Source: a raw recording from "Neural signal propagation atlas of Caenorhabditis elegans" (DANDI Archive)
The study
The authors activate single head neurons of immobilized, awake C. elegans one at a time with a cell-sized two-photon spot, while imaging calcium across the head, to measure how signals pass between neurons and compare this with the anatomical wiring.

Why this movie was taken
It is one excerpt of many recordings collected for the atlas, not chosen for what it shows. Worm 108 is an L4 larva, wild-type background (AML462), with nuclear GCaMP6s (brighter with more calcium) and the light-activated actuator GUR-3/PRDX-2 throughout its neurons. Left: fluorescence; small spots are neuronal nuclei, much larger blobs probably not neurons. Right: dF/F against the first 7 s, orange up, blue down, saturating at +/-100%, each frame averaged with the one before. Each frame is a maximum projection of a depth sweep of about 25 planes, so depth is lost; 2 volumes/s, 0 to 58.49 s. Pulses are aimed at unidentified neurons at 7.3-7.8 s (32% from left, 46% from top of each panel) and 38.0-38.5 s (40%, 39%). A ring marks the aim from 3 s before each pulse, red during it. A flash only during a pulse can be laser artefact. Motion and bleaching are uncorrected; movement gives paired orange and blue edges. Scale is not recorded.

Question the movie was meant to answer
Does calcium change in the targeted neuron or in others around each pulse, and if so where, when and in which direction?

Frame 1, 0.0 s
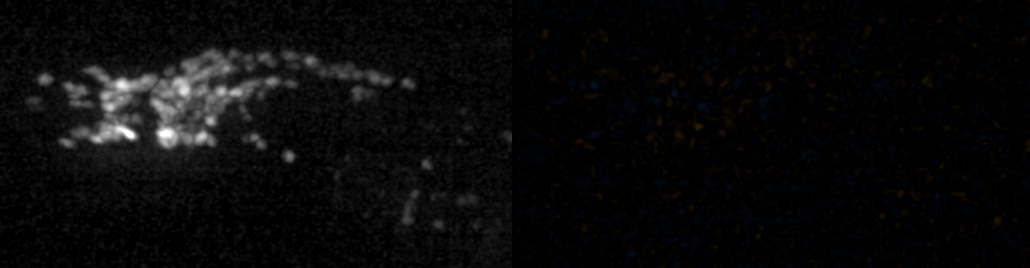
The head nervous system of this worm is at its unstimulated baseline. Its neuronal cell bodies pack into ganglia around the nerve ring, the neuropil where most head synapses and many gap junctions form. Because GCaMP6s is confined to nuclei, the movie shows which cells hold calcium but not the processes joining them. The nuclei form two dense groups separated by a sparser gap, probably the nerve ring, with anterior ganglia on the side toward the tip of the nose. A file of nuclei trailing the other way is probably posterior ganglia leading into a nerve cord.

Many C. elegans neurons signal with graded potentials, and voltage-gated calcium entry accompanies depolarization. Nuclear calcium follows more slowly, so events should last seconds. GUR-3, working with PRDX-2, makes a neuron excitable by light. The pulse should therefore depolarize one cell, and synapses, gap junctions or released neuropeptides could then raise or lower calcium in others.

Nuclei already differ in brightness, but resting calcium, reporter expression and overlap in depth all contribute. Relative to the first 7 s, the map holds only faint, scattered increases and decreases, with no neuron-sized event standing out. Since this frame is part of that baseline, the flat map mainly indicates no large spontaneous transient at this moment.

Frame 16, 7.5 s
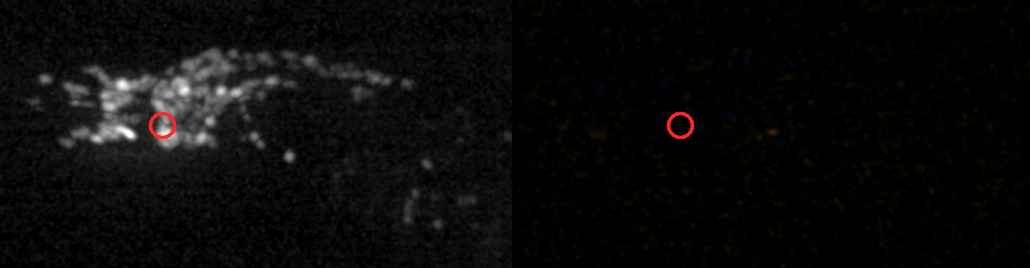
The light pulse is now reaching its target, a cell at the edge of the ganglion just behind the presumed nerve ring, but neither that cell nor its neighbours show a calcium rise yet. Inside the ring the map stays as dark as during the preceding seconds. Through the baseline most head neurons held steady calcium, with only faint flicker, so a later rise or fall would start from a quiet background. The bright nucleus inside the ring is a mild exception: it dims by somewhat over a tenth before the pulse, so any later increase there must be judged against a falling level.

A silent target this early does not mean GUR-3 failed. The pulse began about 0.2 s ago, and this map is averaged with a pre-pulse volume. Current through the light-gated pathway, calcium entry and its spread into the nucleus, where GCaMP6s sits, probably need longer.

The one small increase lies by a few isolated nuclei further back and has a decrease beside it. A slight shift of those nuclei explains it better than a transmitted signal.

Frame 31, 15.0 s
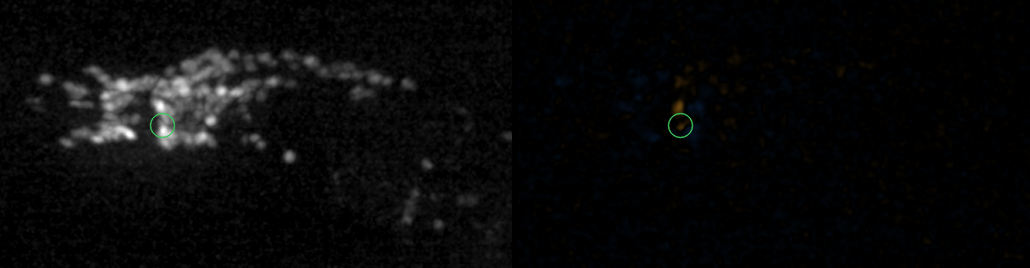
A neuron beside the target, on the same edge of the ganglion facing the presumed nerve ring, is gaining calcium. Its nucleus is unremarkable until 11 s, starts to brighten at about 11.5 s and is still climbing at 15 s, roughly half above baseline, so this is sustained and neuron-sized rather than flicker. A smaller rise appears inside the ring over the same seconds, where a compact nucleus regains the calcium it had lost since the start.

The targeted cell shows no clear increase in the first three seconds after the pulse, and the in-ring rise begins about 4 to 5 s after it. Such delays are not unusual for this preparation: in other recordings of this dataset, targeted neurons began to rise anywhere from under 1 s to about 5 s after their pulse. Slow GUR-3/PRDX-2 activation could therefore account for the target, with the neighbour recruited through synapses, gap junctions or peptides. However, the two cells rise nearly together, so the target is not seen to lead. Shared input or a spontaneous event remains possible, and one pulse cannot decide.

Weak decreases flank the pair and touch the anterior ganglia; the nucleus behind the neighbour is down by about a quarter. The head has moved sideways by only a few hundredths of a nuclear width, too little to make these changes, so some may be real falls in calcium. Most other head neurons stay near baseline, so any spread is local so far.

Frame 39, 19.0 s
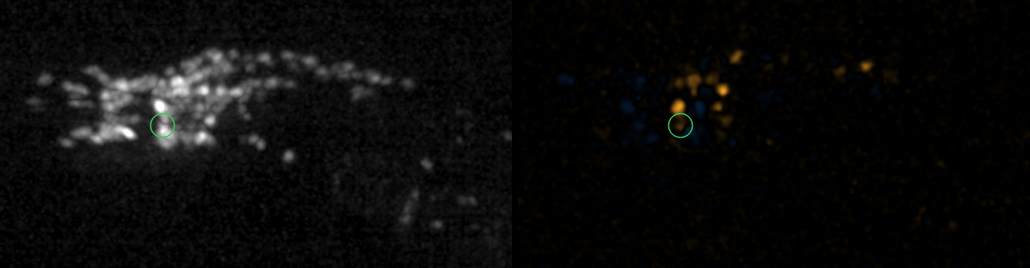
Calcium is now rising in a scattered set of neurons, so the activity is no longer local to the targeted cell. Faint increases appear around 15 to 16.5 s in several nuclei of the ganglion behind the presumed nerve ring, and in one far back along the posterior file. By 18.5 to 19 s several of these have become compact, neuron-sized signals, some already about doubled. The neighbour of the target has also climbed to a new high, while the signal inside the ring stays small.

This looks more like a group of coupled neurons recruited together than a wave spreading from cell to cell, because distant members rise alongside near ones. In other head-wide recordings of restrained worms, neurons grouped with the backward-command neuron AVA switch together between long-lasting levels, opposite to a group that includes the RME motor neurons (PMC13661047). The pulse may have triggered such a state, but a delay of about 8 to 9 s and the modest target response also allow a spontaneous one.

A second set of nuclei dims over the same seconds. Two in the anterior ganglia are down by a fifth to a third, and one among the rising cells by about a third, while many others stay level. This opposite change fits a network switch, and reciprocal inhibition could produce it, but no synaptic cause is visible.

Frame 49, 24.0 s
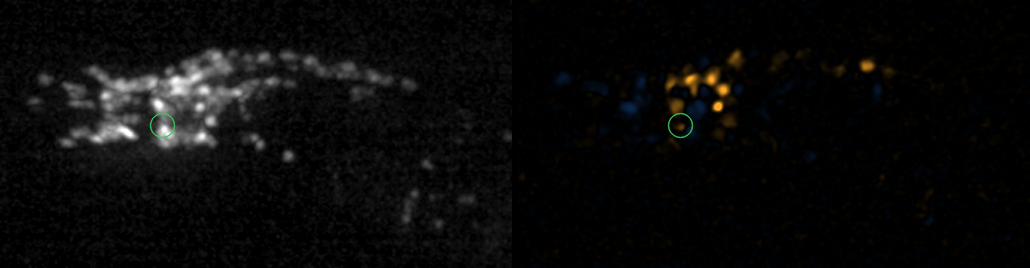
The recruited neurons are now holding a shared high-calcium state, with few new members added. In the ganglion behind the presumed nerve ring, several nuclei climb further until about 22.5 s and then stay high. One on the side away from the target goes from modest to among the strongest. The distant neuron in the posterior file stays raised with them. Such a plateau, long after a half-second pulse, probably reflects persistent depolarization supported by mutual excitation or gap junctions, although slow nuclear GCaMP6s decay prolongs it.

The target's neighbour belongs to this plateau. It dims and recovers for a second or so at a time, but its nucleus stays well above baseline throughout, so these swings are more likely uneven sampling of the nucleus in depth than the cell leaving the group. The signal inside the ring stays small.

Several nuclei among the active cells, others in the anterior ganglia and one beside the posterior file keep losing brightness, and some are now a quarter to two fifths below baseline. Other nuclei keep their brightness, so bleaching does not explain the losses, and the sideways movement is too small. They probably report falling calcium in neurons opposed to the recruited group.

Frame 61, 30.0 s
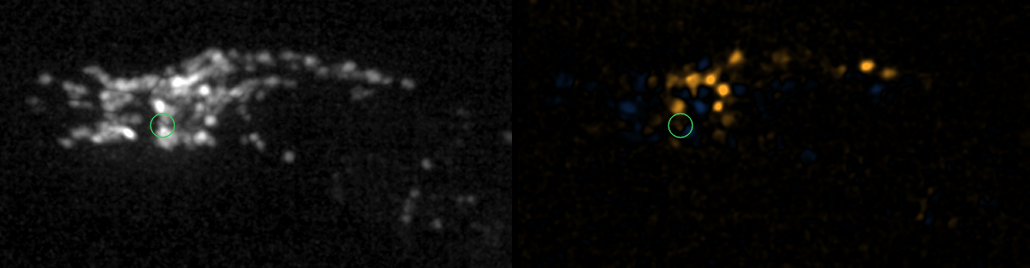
The recruited neurons are sustaining their shared high-calcium state, now more than 20 s after the pulse. The same nuclei behind the presumed nerve ring stay high to 30 s, and so does the distant cell in the posterior file. Nuclear GCaMP6s decay alone is unlikely to hold so flat a level, which favours continued calcium entry, probably from persistent depolarization. The posterior neuron just behind that distant cell climbs from faint to distinct by 30 s, perhaps a slower or more weakly driven member.

The target's neighbour remains raised, alternating between stronger and weaker levels from one second to the next while nearby signals also change shape. That suggests small displacement or depth sampling rather than calcium oscillation.

The small signal inside the ring fades nearly to baseline, so the plateau does not appear to need sustained activity in the target. The decreases deepen: a bright nucleus behind the core, which had stayed bright until about 15 s, is now a third dimmer, and the one beside the posterior file has lost nearly half its signal. Neurons opposed to the recruited group are thus probably still losing calcium during the plateau, although the movie does not show whether inhibition or loss of excitation is the cause.

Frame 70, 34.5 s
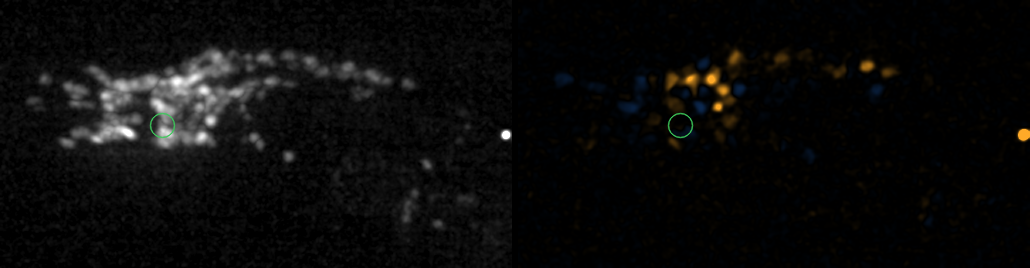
The recruited neurons still hold their shared high-calcium state about 27 s after the pulse, although parts of it are weakening. The core nuclei behind the presumed nerve ring stay strongly raised, while the distant neuron in the posterior file eases somewhat but stays high. That pattern suggests ongoing depolarization with slightly reduced calcium entry in some members; a small depth shift could also contribute.

The target's neighbour weakens most. From about 31 s its increase falls by more than half, and its nucleus is clearly dimmer by 34.5 s, whereas the core persists, so the plateau probably does not depend on it. The targeted cell is back at its level just before the pulse.

The opposed nuclei in the anterior ganglia and between the active cells stay low, several at a third to a half below baseline, without recovering as the neighbour weakens. The abrupt, saturated disc far from the ganglia at 34.5 s is probably an imaging artefact, not a neuron firing. The second pulse will therefore arrive in an already active network.

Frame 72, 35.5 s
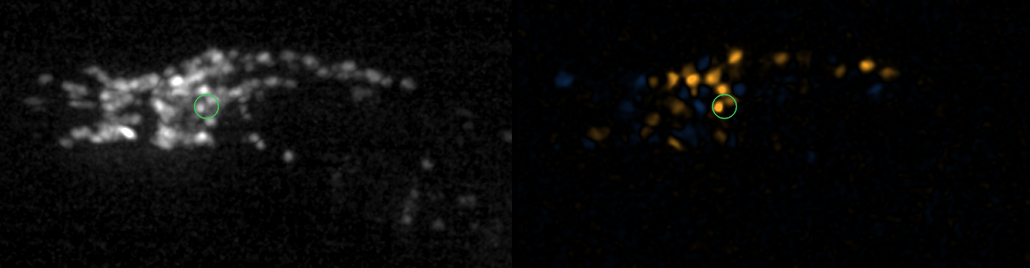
The recruited neurons continue their shared high-calcium state, with the core nuclei behind the presumed nerve ring and the distant posterior cells still raised, so nothing suggests the network is resetting before the second pulse. The new aim falls among these active cells: a strongly raised core nucleus lies just inside the ring edge, and it was already high before the ring moved there. Any response at 38 s must therefore be judged against this raised calcium, not the quiet early baseline, and GCaMP6s may have less room to brighten.

The first target's neighbour brightens for a single volume at 35 s but is weaker again by 35.5 s, so it is still losing calcium rather than rejoining the group. Small rises and falls appear side by side along the ganglion edge and in the anterior ganglia, while one anterior decrease weakens within a second. Slight tissue movement explains these quick changes better than new excitation or inhibition. The isolated disc lasted only one volume, consistent with an artefact.

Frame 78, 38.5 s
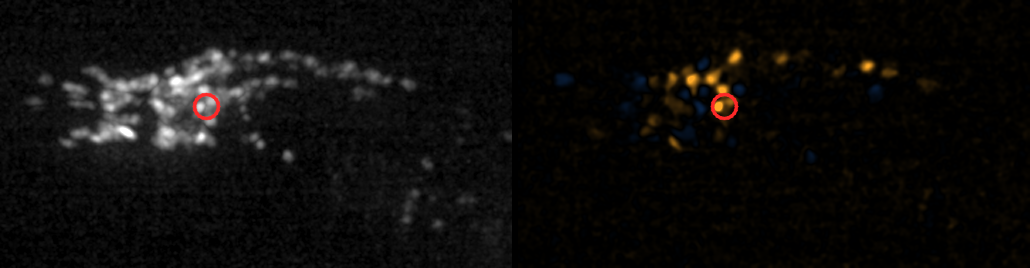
The second pulse lands on a network still in its high-calcium state and has not visibly changed it yet. The raised nucleus just inside the ring edge dims slightly by 38.0 s and is back at 38.5 s, a swing no larger than those before the pulse, so it is not evidence of a response. The centre of the aim shows only a weak signal, so the illuminated neuron may be a quieter cell beside that nucleus.

As with the first pulse, current through the GUR-3/PRDX-2 pathway and calcium reaching the nucleus probably need longer than half a second. The faint increase across the whole field at 38.5 s, including tissue-free areas, is probably pulse light rather than calcium.

Core neurons and the distant posterior cell stay raised. Core nuclei trade brightness from volume to volume, probably through small movements, while signals near the first target remain weak. The anterior decreases persist without deepening at the pulse, so it has caused no detectable inhibition so far.

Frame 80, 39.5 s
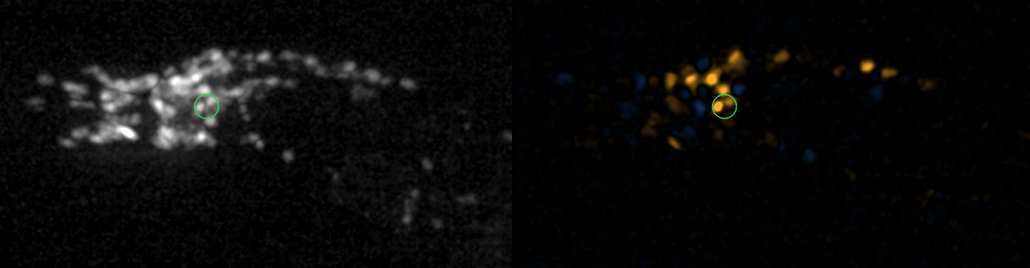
The second pulse has ended without a clear calcium response in its target or a change in the network's high-calcium state. The raised nucleus at the ring edge looks slightly fuller at 39.0 s but climbs no further by 39.5 s. A weaker neighbour within the ring seems more distinct, but the thicker pulse ring partly hid it before, so new calcium entry is uncertain. If that neighbour is the illuminated cell, a slow GUR-3/PRDX-2 response could still develop; one second is short for nuclear GCaMP6s.

One core neuron strengthens over the same second while another, at the ganglion's outer edge, weakens and its signal spreads. These opposite changes resemble the earlier exchanges between neighbours and probably reflect small displacement rather than transmission. The posterior pair stays raised, and the anterior decreases do not deepen, so neither added excitation nor inhibition is evident. The faint field-wide increase is gone by 39.5 s, supporting its reading as pulse light.

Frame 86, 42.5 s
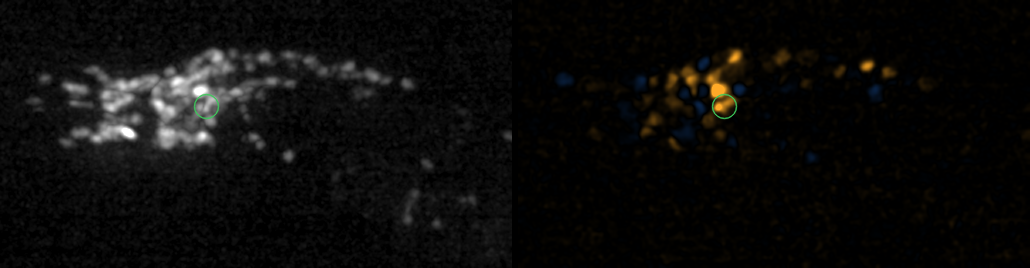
A previously quiet neuron bordering the second target, just outside the ring on its noseward side, is gaining calcium strongly, the clearest change since the pulse. It overlaps a core nucleus that was already raised, but it is a different cell: its own nucleus shows no change up to 39.5 s, brightens at 40 to 40.5 s, and from 41 s is at the ceiling of the GCaMP6s image, while the core nucleus beside it keeps its level. A steep climb within about a second, maintained through 42.5 s, fits calcium entry better than the earlier back-and-forth exchanges.

The timing, roughly 2 s after pulse onset, suits GUR-3/PRDX-2 activation and nuclear lag. This cell may have been illuminated directly if the spot was slightly off, or driven by the target through a synapse or gap junction. Inside the ring, the weaker cell at the centre of the aim is also brightening, more slowly: by 41.5 to 42.5 s it is well above its level before the pulse. The raised nucleus at the ring edge only fluctuates. The target is therefore probably responding, but it is not seen to lead.

Other core cells still fluctuate, the posterior pair stays raised, and the decreases do not deepen clearly, so any response remains local.

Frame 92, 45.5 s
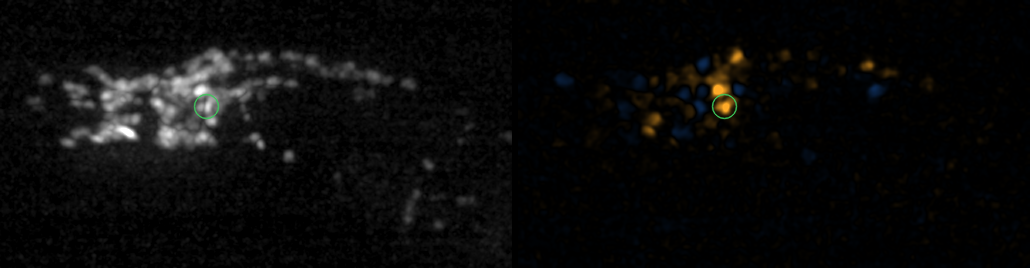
The neuron at the centre of the second aim is now gaining calcium strongly, about 5 s after the pulse began. Inside the ring, the weaker cell steps up at 43.0 s, becomes the brightest there by 44.0 s and stays near saturation on the map through 45.5 s, at more than twice its level before the pulse. The whole head shifts at about 43 s, but by less than a tenth of a nuclear width, while the two nuclei in the ring lie most of a nucleus apart. The shift could sharpen the step but not exchange the cells. This supports the quieter cell as the illuminated one, probably responding slowly through GUR-3/PRDX-2.

The bordering neuron reached its peak about 2 s earlier and remains high, its signal shrinking slightly by 45.5 s. That order does not fit simple target-to-neighbour transmission, unless nuclear lag differs between them or both cells were lit.

The recruited group is losing calcium over the same seconds. The raised nucleus at the ring edge falls by a third, and several core cells and the posterior pair are weaker at 45.5 s, so the shared state is waning. Near the first target, the neighbour that rose after the first pulse is close to baseline; the signals now growing there belong to an anterior nucleus across the presumed nerve ring and to a cell just behind the neighbour. The decreases do not deepen consistently.

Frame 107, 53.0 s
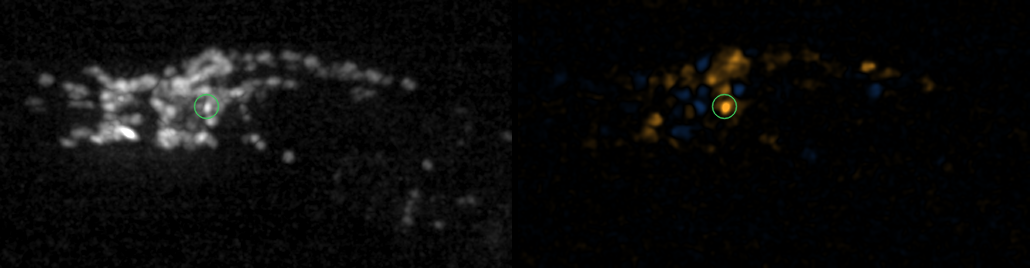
The two neurons that responded around the second pulse now part ways: the bordering cell loses calcium while the cell at the centre of the aim keeps it. The bordering nucleus is still near its peak at 45.5 s, fades steadily through 47 to 49 s and no longer stands out from its surroundings by 50.5 s. Its rise and fall took about 10 s, as expected for a transient response followed by calcium clearance and slow nuclear GCaMP6s decay. The aimed cell stays near saturation to 53 s, 15 s after the pulse, probably through continued calcium entry. Sustained target activity therefore does not hold its neighbour high, although an adapting synapse could still link them.

The shared state has partly run down. Between about 46 and 50 s several core nuclei lose roughly half of their increase, as does the distant posterior neuron, and the core nucleus at the ring edge becomes faint; they then level off above baseline rather than switching off. Outer-edge core cells hold up better, so the group no longer behaves as a single unit. The first target's neighbour is at baseline and the first target itself is nearly a third below it, so both have outlived any excitation from the first pulse. An anterior nucleus across the presumed nerve ring stays raised. Most opposed nuclei stay low although the group has weakened, so their fall does not simply mirror its strength.

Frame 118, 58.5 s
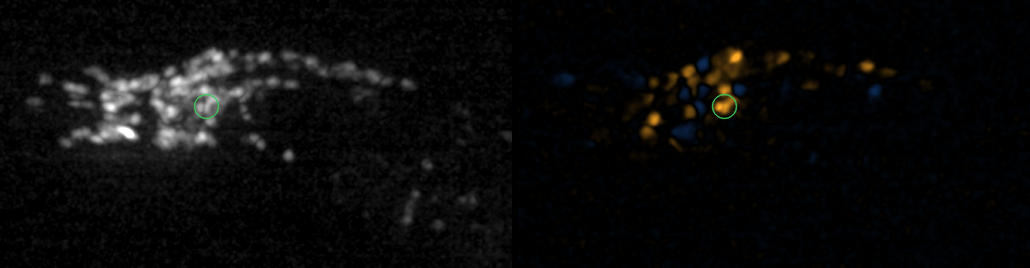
The network ends the recording with part of the shared state returning. After running down to a low near 51 s, several core nuclei gain calcium again from about 53 s: the core nucleus next to the second aim, the one at its ring edge, the outer-edge neuron and the nearer posterior neuron are all brighter by 57 to 58.5 s, though most stay below their earlier plateau. Several separate members recover together, which favours a renewed shared drive over movement of one cell. The group came up once without a pulse at that moment, so this network can probably change level by itself.

At the second aim, the single compact signal becomes two lobes by 55 s because two nuclei are now bright: the aimed cell, still well above its level before the pulse but slightly reduced, and the recovering core nucleus at the ring edge. Between volumes one or the other looks stronger. Nuclear GCaMP6s is too slow for such quick reversals, so this flicker, present since before the first pulse, probably reflects depth sampling. It does not remove the aimed cell's increase, which has lasted about 15 s.

The rise near the first target is in an anterior nucleus across the presumed nerve ring, now more than doubled, and not in the neighbour, which stays at baseline. Most opposed nuclei remain low, although one in the anterior ganglia has regained part of its loss. Neither pulse shows a clear target-first response spreading outward.

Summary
Head neurons signal through synapses, gap junctions and peptides, and nuclear GCaMP6s reports the resulting calcium changes with delay. Through the first 7 s, the network was quiet. After the first pulse (7.3-7.8 s), a neuron beside the target gained calcium from about 11.5 s and was strongly raised at 19 s, while a nucleus inside the aim rose modestly at the same time. From 15-19 s, scattered neurons behind the presumed nerve ring and in the posterior file rose together, and another set, in the anterior ganglia and among the active cells, dimmed by a quarter to a half. The recruited group stayed high until about 43 s, probably through continued depolarization. The neighbour began to fall earlier, from about 31 s, and reached baseline by about 49 s.

The second pulse (38.0-38.5 s) met this active state. A quiet neuron bordering the aim rose from 40 s, was at its peak from 41 to about 45 s and faded by 50.5 s. The cell at the centre of the aim rose more slowly, reached its plateau at 43 s and stayed high to the end. The group partly ran down between 43 and 50 s and partly recovered from 53 s.

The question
The movie answers partly. Calcium rises after both pulses, but neither target clearly responds first. After pulse one, the target shows a modest increase from about 12 s that ends by 34.5 s; its neighbour rises from 11.5 s, and a distributed group is raised at 19 s and still raised at 35.5 s. After pulse two, the bordering neuron rises within about 2 s and later declines; the aimed cell climbs to more than twice its level before the pulse within about 5 s and holds it. Decreases begin near 13-16 s, together with the group's rise, and mostly persist; sideways movement is too small to make them and uniform bleaching does not fit, but they do not change clearly at pulse two. With one pulse per site and no unstimulated control, neither causation nor a transmission route is established.

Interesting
First, one group of neurons switches on while another dims. In other restrained worms, AVA-group and RME-group neurons hold opposite, long-lasting levels (PMC13661047), so this could be a command-state switch, perhaps toward reversal. I am fairly confident of the opposite changes, but not of their cause or the cells' identity. NeuroPAL identification, repeated and sham pulses, and gap-junction or peptide-release mutants would test this.

Second, neurons beside both aims respond as early as, or faster than, the targets. This could mean strong coupling, off-target light or slow target actuation; in other recordings of this dataset, targets began to rise from under 1 s to about 5 s after their pulse. Confidence is good for the neighbours' rises and for the second target's, and low for the explanation. Stepping the spot across single cells in tracked, depth-resolved volumes, with and without GUR-3/PRDX-2 or synaptic transmission, would separate these.

Third, the bordering cell's rise ends within about 10 s while the aimed cell stays high, which could reflect adaptation or a separate input. The group runs down over the same seconds, so a change of network state may contribute. Repeating the pulse in quiet and active states, with a calcium-insensitive nuclear reference, would test state dependence and movement.

